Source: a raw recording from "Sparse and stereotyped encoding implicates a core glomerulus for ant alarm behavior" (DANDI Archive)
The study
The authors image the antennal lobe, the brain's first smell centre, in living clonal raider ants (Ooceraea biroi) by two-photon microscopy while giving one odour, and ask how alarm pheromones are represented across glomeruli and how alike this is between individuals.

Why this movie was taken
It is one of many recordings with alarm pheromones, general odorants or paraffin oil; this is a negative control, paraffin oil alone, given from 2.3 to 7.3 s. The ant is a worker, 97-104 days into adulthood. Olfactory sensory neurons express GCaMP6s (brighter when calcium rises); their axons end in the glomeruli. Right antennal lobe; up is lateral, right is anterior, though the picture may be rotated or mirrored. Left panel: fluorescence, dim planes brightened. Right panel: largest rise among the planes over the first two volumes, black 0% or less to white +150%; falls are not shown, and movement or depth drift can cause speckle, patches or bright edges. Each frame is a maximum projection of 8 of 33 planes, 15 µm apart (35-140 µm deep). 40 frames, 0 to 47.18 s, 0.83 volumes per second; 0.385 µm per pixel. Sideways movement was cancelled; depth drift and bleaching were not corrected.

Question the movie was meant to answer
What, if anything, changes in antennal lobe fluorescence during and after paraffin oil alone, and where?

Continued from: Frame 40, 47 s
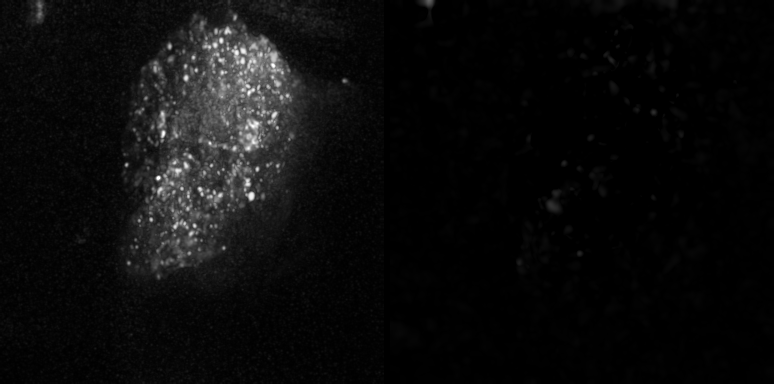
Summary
Olfactory sensory neurons carry odour signals from the antenna to glomeruli in the antennal lobe. When they fire, calcium enters their terminals and GCaMP6s brightens, so this movie reports the lobe's input, not the projection neurons' output. The tissue is already moving slightly at 0–1 s, before the oil. At 2 s, around oil onset, patches rise as rims and puncta are replaced, so the lobe probably moved in depth; its total fluorescence rises only about 1%. This is the strongest burst on the map, but the lobe later dims by nearly a fifth, which shrinks later rises. It collapses at 6 s, while oil is still flowing and the resting anatomy largely returns. From 8 to 46 s similar central, posterior and marginal signals come and go, often with changes outside the lobe, and the resting position is only partly regained. Repeated movement, with tilt and slow drift, explains this better than sensory firing. One rise behaves differently: beads along the edge of a central glomerulus brighten abruptly at 16 s, then fade with a half-time of about 6 s through several shifts. The axons never show sustained, coordinated activation locked to the oil.

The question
Paraffin oil alone evoked no convincing response in the sensory axons during or after delivery. Apparent rises appear in the central lobe, the posterior and posterior-medial lobe and along the anterior-medial margin, but they recur long after the oil ended (11, 16, 31 and 39 s), usually with altered anatomy. The collapse at 6 s argues most strongly against an odour response. The movie answers partly: a strong, lasting or widespread response is unlikely, but weak or brief calcium entry could be hidden, especially in the anterior rise at 4–5 s, the small central spot that emerges at 8 s just after the oil ends, and the smooth central and posterior-medial patches at 34–35 s. The rise at 16 s comes almost 9 s after the oil and is probably unrelated to it. Falls in calcium cannot be judged from the map.

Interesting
1. The lobe moves repeatedly, without further stimulation. Two other ants given only paraffin oil show similar shifting patches. Muscle contraction or gut or haemolymph pumping could drive this. I am fairly confident of movement, but not of its cause or true rhythm. Faster imaging with a calcium-insensitive red marker, alongside video of the ant and blank trials, would test both.

2. The bright anterior cluster loses well over a third of its fluorescence, the rest of the lobe about a fifth. In two other recordings from this ant, a patch matching it in place and shape starts dimmer, brightens after 6-methyl-5-hepten-2-one and is still raised when they end. It may therefore include pheromone-sensitive glomeruli still emptying calcium from an earlier trial. My confidence is low: the order of trials is not known to me, and bleaching or depth drift could cause the fade, as bright patches in other ants given only the oil also dim. Depth-registered traces, longer gaps between trials and a ratiometric reporter would test it.

3. The 16 s rise could be spontaneous calcium in the axons of one glomerulus, or a rim tilted lastingly into the imaged planes. I cannot choose between them. Full-depth volumes with a red reference marker would.

4. Some probable glomeruli appear as bright rims with dimmer centres, at the medial end at 0 s and posteriorly at 31 and 39 s. In most honeybee glomeruli, sensory terminals fill an outer cortex and leave the core free (PMC3807565). I am moderately confident of the rims, less so of the wiring. High-resolution stacks with synaptic and projection-neuron labels would test it.

